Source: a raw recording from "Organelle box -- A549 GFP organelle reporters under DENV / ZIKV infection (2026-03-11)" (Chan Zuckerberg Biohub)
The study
Live A549 human lung adenocarcinoma cells, each well carrying one GFP-tagged organelle marker, were imaged in 3D on a spinning-disk confocal, uninfected or infected with Dengue or Zika virus, to follow organelles and cell shape over time.

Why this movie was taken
It is one uninfected control field (well A3) of the PNPLA2 set, which has 17 control fields (two wells), 9 Dengue and 9 Zika fields. It was not chosen for what it shows and may be uneventful. Left: GFP-tagged PNPLA2, a marker for lipid droplets, as the archive's maximum projection, which may not span the whole cell depth; gamma 0.7, fixed contrast, brightest parts can saturate. Right: label-free phase of the same field, one plane, reconstructed from brightfield. No channel reports infection, and the virtual-stain channels are not shown. Scale 0.353 µm per pixel. Only 4 frames, at 0, 6, 12 and 18 h after the first frame, so cells can move, divide or detach unseen between them. No correction for bleaching, drift or focus was added. Fields of one well may overlap and are not independent replicates.

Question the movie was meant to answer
Without virus, how do the PNPLA2-GFP signal and the number, shape and arrangement of the cells compare across the four time points, as a baseline for the infected wells?

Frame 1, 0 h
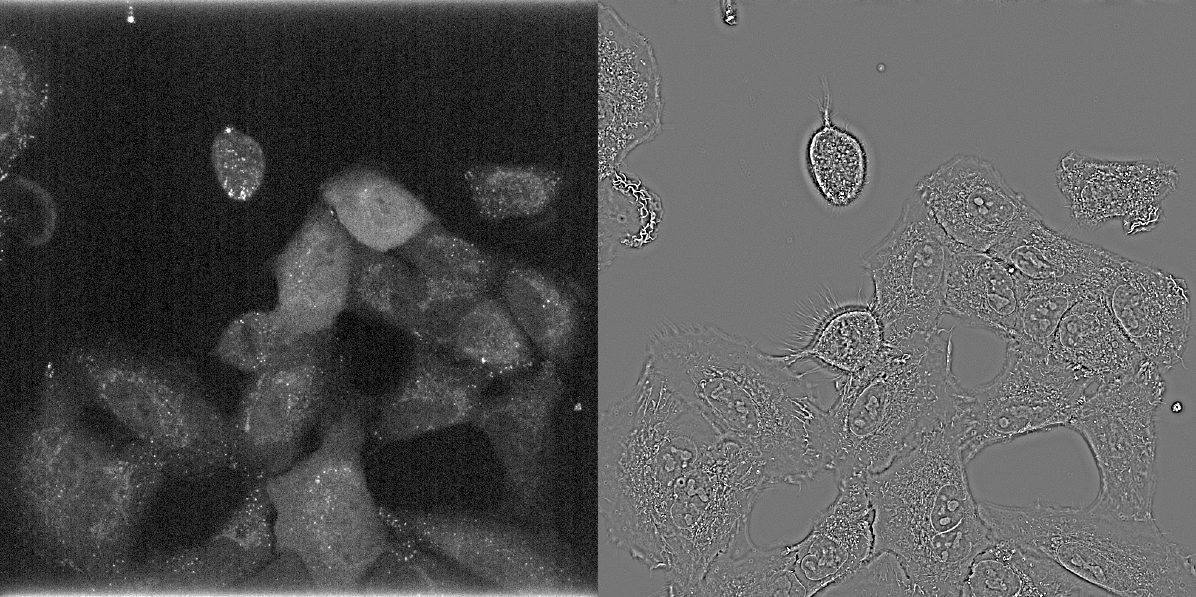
These A549 lung epithelial cells carry GFP-tagged PNPLA2, better known as ATGL, the lipase that makes the first cut in stored triglyceride. Lipid droplets hold that fat under a phospholipid monolayer. In other work, PNPLA2 reaches droplets from the ER, where ABHD5 activates it and G0S2 restrains it, releasing fatty acids for energy or membrane synthesis [PMC6439276]. Dengue and Zika are known to exploit droplets and their lipids [PMC7662613], so this uninfected field shows how much marker and cell shape vary without virus.

At the start, most cells form a loose, well-spread epithelial island, with flat edges, visible nuclei and nucleoli, and three cell-free gaps. PNPLA2-GFP is split between a diffuse pool and small puncta, often gathered around the nucleus; the puncta are probably droplet-associated, though no lipid dye confirms it. Neighbours differ up to about threefold. Three cells are strongly diffuse, probably reflecting higher expression: the brightest, at the island's tip, shows few puncta, but a binucleate one low in the island also holds many.

A rounded cell at the island margin trails radiating retraction fibres, so it has pulled in from a wider footprint. The marker is excluded from a band about 4 by 11 µm across its middle, which would fit a metaphase plate seen edge-on or a squeezed nucleus; chromosomes are not labelled. A compact, isolated cell above the island has a single tether and over half its punctate signal in the third nearest the island; rounding thickens the cell and may concentrate its signal.

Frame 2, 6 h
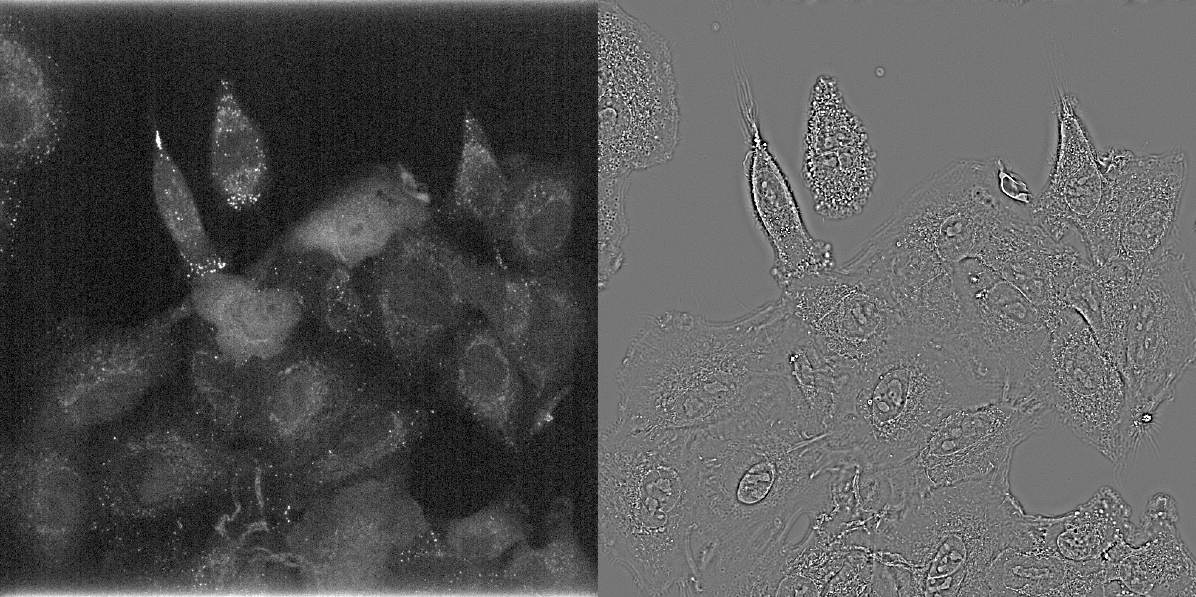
The epithelial island has spread and rearranged: cells have closed the upper gap and nearly closed one of the two lower ones, extending broad, thin lamellae, while the other lower gap remains. Migration and spreading, probably driven by actin and new adhesions, explain this without requiring division. No rounded cell remains at the margin, so that cell may have divided, respread or moved.

The compact cell above the island has flattened into a tapered one in the same place and shows at least two closely pressed nuclei. It was therefore either binucleate already or has left mitosis without separating. The spindle cell beside it is more likely a migrant than its daughter: its long trailing fibres run back to where a cell tip with bright marker stood at the edge of view at 0 h, so it has probably crawled in and now presses its front against a diffuse island cell. Both carry PNPLA2-GFP puncta clustered at the end nearer the island, and in the tapered cell these tend to sit on refractile granules, which supports a droplet identity. That cell's asymmetry was already present when it was compact, so it survived the change of shape.

The three strongly diffuse cells can probably be followed, so expression differences persist; the binucleate one shows fewer puncta than before. Many flattened neighbours look dimmer, while the number of puncta across the field is almost unchanged; thinning, bleaching or focus could explain the dimming. The curved bright bands low in the island are probably folded or overlapping cell edges, not droplets.

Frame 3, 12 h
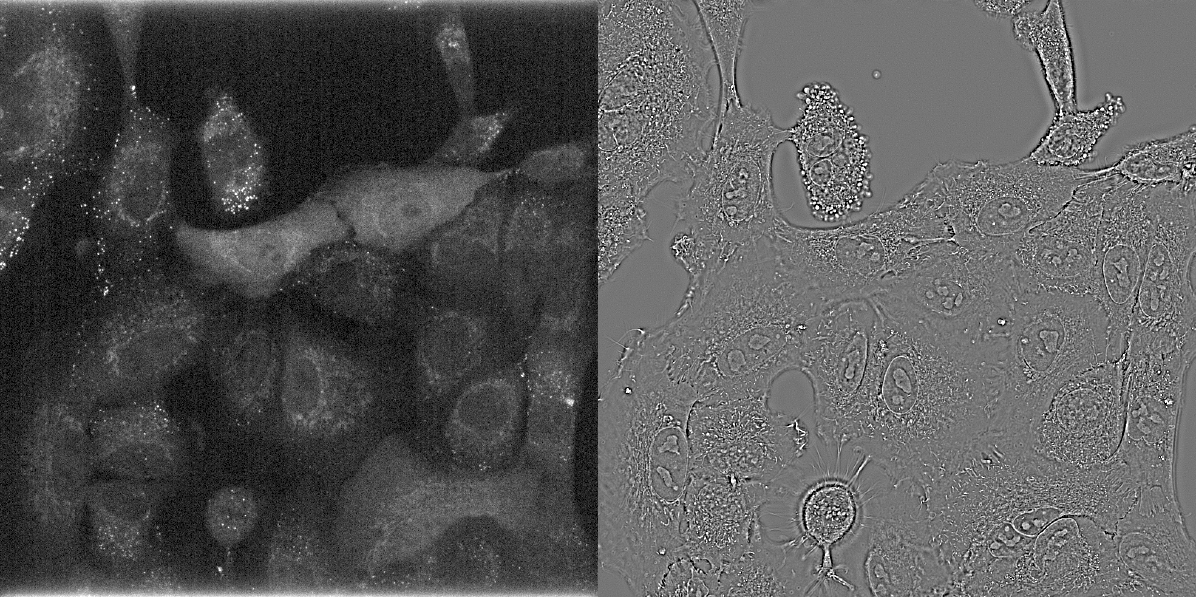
The epithelial sheet keeps remodelling by migration, spreading and probably division. The remaining lower gap has closed within view, a smaller one has opened between sheet cells, and new cells have come in along the upper and left edges. Two cells low in the sheet now mirror each other: a dark boundary and a bright midbody-like remnant lie between them, and each keeps its PNPLA2-GFP puncta on the side away from its sister. They are probably daughters of a division since 6 h, each inheriting puncta.

Two strongly diffuse cells lie side by side along the upper margin, one with a smooth concave edge that suggests tension, perhaps from cortical actomyosin. If they are the same cells as before, their expression difference has lasted 12 h, although their signal has fallen by about a seventh to a quarter since 0 h.

Near the daughters, a cell has become nearly spherical on radiating retraction fibres, with no clear nucleus. Mitosis is plausible, but detachment or stress is not excluded, since chromosomes are not resolved. It holds diffuse marker and a few puncta. A flat cell elsewhere has a large, round, granular nucleus without distinct nucleoli, perhaps preparing to divide.

The tapered cell, clearly with paired nuclei, now touches a flattened, puncta-bearing neighbour through a thin bridge; that neighbour may be the spindle cell respread. Its puncta stay crowded at the sheet-facing end, so that asymmetry is sustained. The curved bands are gone, fitting transient folded edges. Most sheet cells still show faint perinuclear signal, with no field-wide droplet change.

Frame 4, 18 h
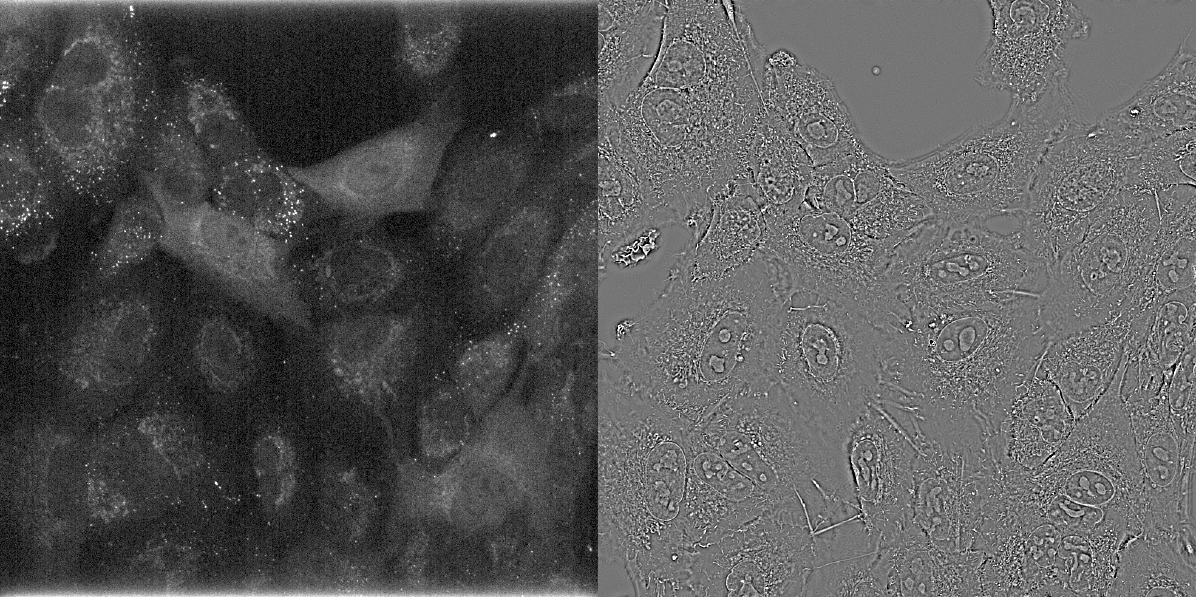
The sheet takes in cells from its margin and becomes more continuous. The separate, puncta-rich cell is gone from the gap, and flattened cells with PNPLA2-GFP puncta now fill that space. The one wedged between the two strongly diffuse cells has the same paired, touching nuclei and one-sided puncta, so it is very probably the same cell, now attached and respread; others may have arrived from the left. The two diffuse cells have separated, one stretching into the sheet. Puncta-rich and diffuse cells touch yet keep their patterns, as they did at 6 h, so the difference is probably cell-intrinsic, from expression level or stored lipid, rather than set by local surroundings. The three diffuse cells are a quarter to a third dimmer than at 0 h, which spreading or bleaching could explain.

Where the cell with the large granular nucleus lay, two cells now abut with their puncta on opposite outer sides, probably daughters. The earlier mirrored pair still has its nuclei side by side and its puncta facing outward. The spherical cell low in the sheet has gone, and a narrow cell and straight fibres lie near its former site; respreading, division or detachment all remain possible. The earlier small gap has closed, another has opened beneath a diffuse cell, and the slender cells at the upper margin appear to have been replaced by a broader one.

Over 18 h, cell cover rises from about 63% to 92% of the field. The puncta count rises only from about 520 to 600, so puncta per covered area fall by about a fifth, as expected if cells thin while spreading.

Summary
These uninfected A549 cells live as a migrating, growing epithelial sheet. Adhesion and spreading set their shape, and individual cells tend to keep their own balance of diffuse and punctate PNPLA2-GFP. PNPLA2 is known to cut stored triglyceride at droplet surfaces, releasing fatty acids. The puncta are probably droplet-associated, and in one cell they tend to sit on refractile granules, but the movie measures neither lipid nor lipolysis.

At 0 h the cells formed a loose island with gaps, one margin cell rounded on retraction fibres, and a few isolated, puncta-rich cells. By 6 h the island had spread, closing or nearly closing two of three gaps; the compact cell above it had become a tapered, binucleate cell, and a spindle cell had probably crawled in beside it. By 12 h the last lower gap had closed within view, a small one had opened, one cell was nearly spherical, and a mirrored pair of probable daughters had appeared. By 18 h the sheet was almost continuous, the binucleate cell had joined it, and a second probable daughter pair was present. Three strongly diffuse cells can probably be followed throughout, though six-hour gaps leave identities and divisions unproven.

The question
Partly answered. All four frames show puncta and diffuse signal coexisting, with large differences between cells. The puncta count rises slightly, from about 520 to 600, while cell cover rises from about 63% to 92% of the field, so puncta per covered area fall by about a fifth; in three other control fields they fall by 20 to 40%. Mean cell signal drops by about a fifth by 6 h, then holds. Thinning, bleaching and focus prevent reading either fall as less protein or fewer droplets, but infected wells must be judged against them. The arrangement changes most clearly: an open island of roughly 20 cells becomes a nearly continuous sheet with more than 30 in view. Division and migration into the field probably both contribute. Rounded cells appear without virus at 0 and 12 h here, and in another control well, so rounding alone should not be taken as infection. Fields of one well are not independent, so the other well is needed to set the baseline.

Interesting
1. Isolated and loosely attached cells often carry the brightest puncta here, whereas the sheet interior is fainter. Contact or density might alter droplet storage, although thickness could mimic this, diffuse cells also occupy the edge, and in another field of this well crowded cells carry bright puncta. Confidence is low. Plate cells at graded densities and measure neutral-lipid dye per cell volume.

2. Two strongly diffuse cells keep few distinct puncta, even beside a puncta-rich neighbour at 18 h, but a third, binucleate one held many at 0 h and seemed to show fewer by 6 h, so a high diffuse level does not exclude puncta. High PNPLA2-GFP may deplete droplets by lipolysis, as excess ATGL does in fly border cells [PMC13539429], or the excess may hide puncta. The cause is not secure. Combine lipid dye with a catalytically inactive PNPLA2-GFP or the human ATGL inhibitor NG-497 [PMC9011347].

3. The binucleate cell keeps 57 to 65% of its punctate signal in its sheet-facing third at 0, 6 and 12 h, through rounding and respreading, and has coarse granules in phase. Polarity may position droplets, or uneven thickness may gather signal there. The asymmetry is clear, its meaning is uncertain. Image every few minutes with lipid dye and a volume marker, then depolymerise microtubules.

